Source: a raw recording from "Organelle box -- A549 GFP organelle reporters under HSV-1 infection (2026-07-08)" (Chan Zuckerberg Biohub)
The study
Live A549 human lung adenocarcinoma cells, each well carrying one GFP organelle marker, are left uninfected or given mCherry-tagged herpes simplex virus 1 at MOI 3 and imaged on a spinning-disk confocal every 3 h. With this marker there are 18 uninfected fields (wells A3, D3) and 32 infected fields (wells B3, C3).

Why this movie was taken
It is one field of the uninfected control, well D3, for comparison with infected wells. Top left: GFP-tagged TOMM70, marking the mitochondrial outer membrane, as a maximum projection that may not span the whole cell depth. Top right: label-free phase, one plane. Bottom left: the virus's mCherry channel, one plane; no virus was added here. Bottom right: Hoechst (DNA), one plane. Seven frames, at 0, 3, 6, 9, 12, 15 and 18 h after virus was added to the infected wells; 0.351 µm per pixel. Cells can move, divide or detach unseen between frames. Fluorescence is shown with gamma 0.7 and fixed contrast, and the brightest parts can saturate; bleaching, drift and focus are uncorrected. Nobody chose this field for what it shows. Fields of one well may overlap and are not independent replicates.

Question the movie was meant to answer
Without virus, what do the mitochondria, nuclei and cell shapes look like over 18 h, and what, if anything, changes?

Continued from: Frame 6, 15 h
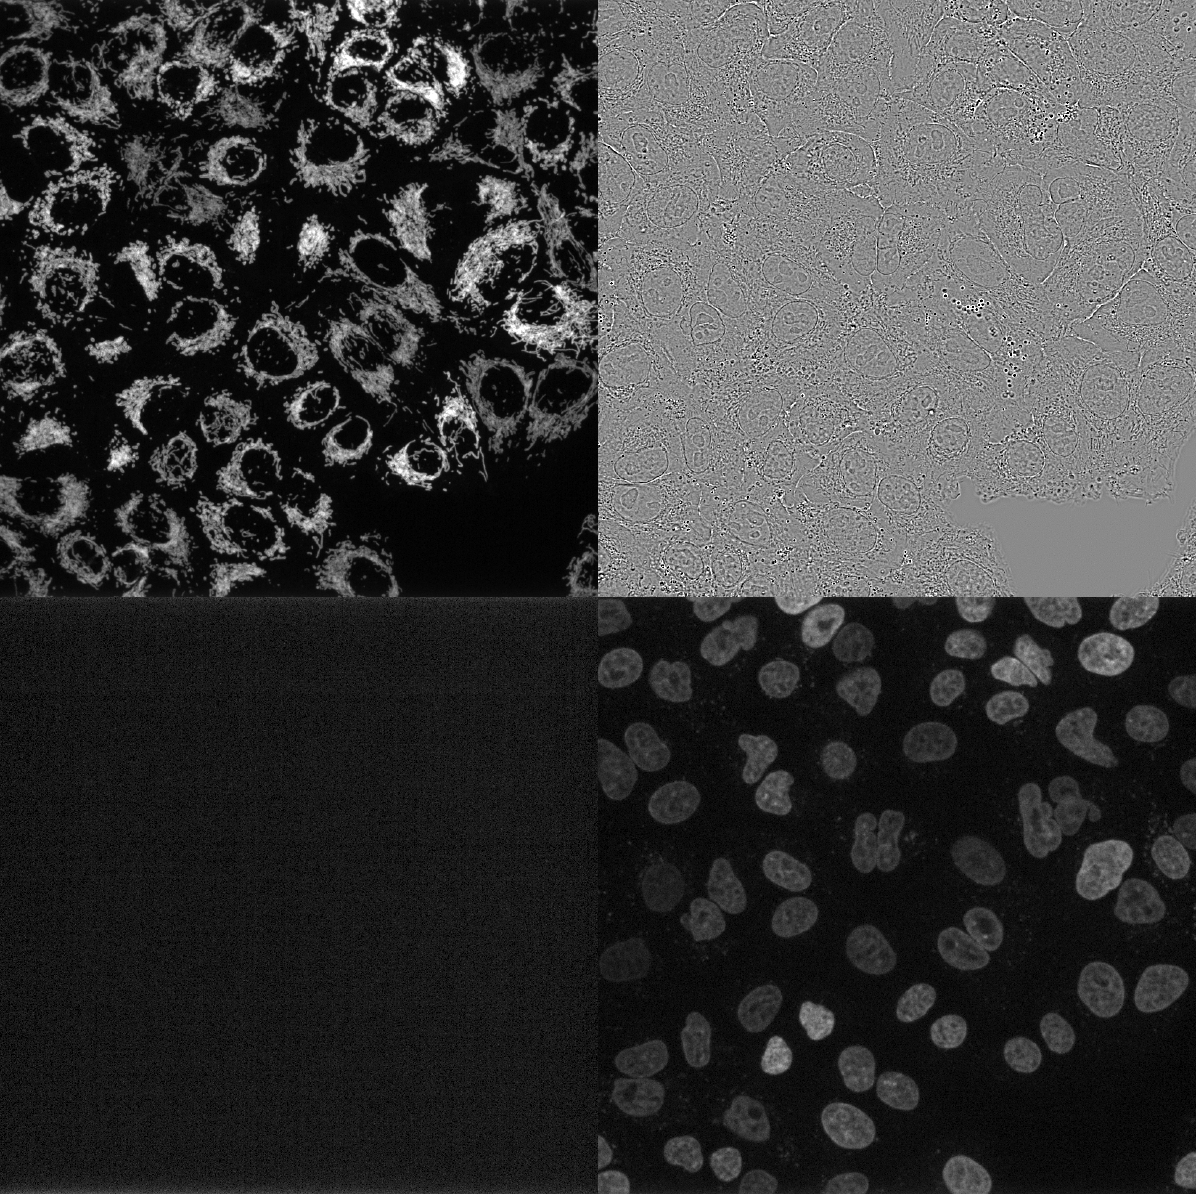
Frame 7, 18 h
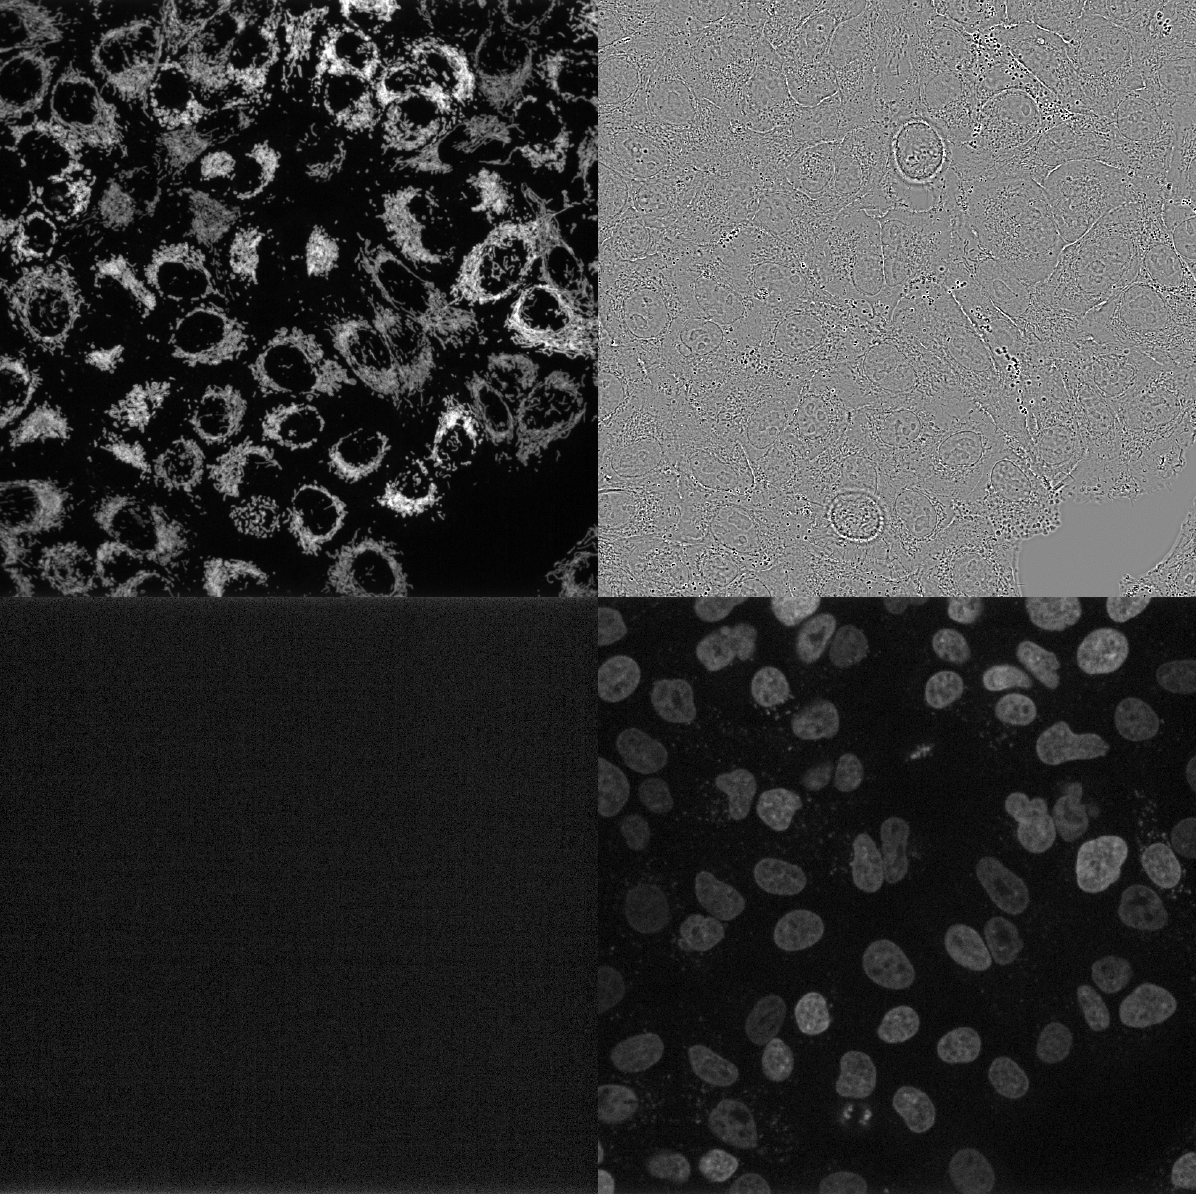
Mitosis continues in this uninfected sheet, with two cells now caught rounded up. In the lower one, the mitochondrial ring has become short, separate pieces spread through the cell, consistent with the mitotic fission known from other cells, which helps share mitochondria between daughters [PMC8595210]. Its condensed DNA forms two similar, roughly parallel bars about 7 µm apart, probably early anaphase, though a single plane through a prometaphase ring could look alike. The upper cell holds a thin chromosome bar, probably an edge-on metaphase plate. Its once broad TOMM70 cap is nearly gone, perhaps because the tall cell extends beyond the projection.

At least three other nuclei have apparently given way to pairs. One dim cell behind the gap left two dim networks, which fits stable reporter level but does not prove it.

Mitochondria across the field are shorter and stubbier than at 15 h, their connected length down by about 15%, with little change in image sharpness. Crowding, fission or the fading of thin links could each contribute, and such shortening would not by itself indicate infection. The sheet has narrowed the gap to about 3% of the field. The adjoining sisters' lobed nuclei are now clearly separate, and mCherry remains at background.

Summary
These A549 cells act as a proliferating, spreading epithelial sheet whose mitochondria and nuclei are rebuilt around each division. At 0 h most mitochondria are threads or short tubules forming perinuclear rings or one-sided caps. Cells with condensed chromosomes appear at 3, 6, 9, 12 and 18 h. Pairs of small nuclei replace single ones in every interval, most often between 12 and 15 h, so many mitoses probably ran unseen between frames. TOMM70-marked mitochondria become compact, fragmented or faint in mitotic cells, and young daughters soon carry rings or flanking caps again, as in the pair seen at 9 h. Visible nuclei, including those cut by the edge, rise from roughly 45 to 75, though immigration may contribute. Cell-free space shrinks in every interval, from about 20% of the field to 3%, through spreading and probably division. Some interphase cells change too: one stretches its mitochondria into long threads at 6 h and regathers them by 9 h. There is no field-wide mitochondrial collapse or obvious wave of death.

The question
Partly answered. Without virus, interphase mitochondria stay mainly perinuclear, field-average TOMM70 brightness does not fall, and most nuclei remain oval and textured. Cell density increases and the sheet closes. Mitotic rounding and chromosome condensation are local, and most divisions that could be followed ended in ordinary daughters; a pair already rounded at 0 h kept lobed nuclei. Two slow field-wide changes also need no virus. Hoechst per nucleus falls by about half, while the field total falls only about a quarter, so sharing of dye between daughters probably adds to bleaching. Mitochondria look stubbier at 18 h. Three other uninfected fields, one from this well, likewise add nuclei, lose cell-free space and dim in Hoechst, and their mitochondria tend to shorten. In one infected field for contrast, nuclei barely increase, cell-free space widens, chromatin collects at the nuclear rim and mCherry appears. Lobed nuclei, rounding, dim TOMM70 and short mitochondria are therefore not specific to infection. mCherry stays at background here throughout. The 3 h spacing leaves lineages and mitotic timing uncertain, and these few fields cannot set the full normal range.

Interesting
1. TOMM70 brightness may pass through division: the bright edge cell and the dim broad cell left similarly bright or dim daughters at 15 h, and cells mostly keep their brightness rank from frame to frame. But several mothers left dimmer daughters, and twelve sister pairs resembled each other only weakly. Low confidence; test with 10 min tracking, z-stacks and an independent mitochondrial marker, and check whether reporter level alters mitochondrial shape.

2. The lobed nuclear mass seen from 3 h is two adjoining cells. It starts as two rounded cells with small bilobed nuclei at 0 h, and from 6 h a phase border runs between two lobed nuclei, each with its own mitochondrial cluster. Probably one abnormal mitosis, or faulty nuclear reassembly, left both sisters misshapen for at least 15 h. The two cells are fairly certain, their common mother and the cause are not; test with membrane and lamin labels, DNA content and 3D imaging.

3. The rounded, granule-crowded mound at 0 h holds two nuclei that can be followed in place to 18 h. It is still crowded with granules at 6 h; by 9 h it has flattened, with a mitochondrial network around each nucleus, and its granules disperse or gather into strings. Two heaped cells may be spreading apart, or one binucleate cell flattening, while granules are consumed or moved. Moderately sure of the flattening, unsure of granule identity; test with BODIPY, lysosome and membrane dyes under rapid imaging.

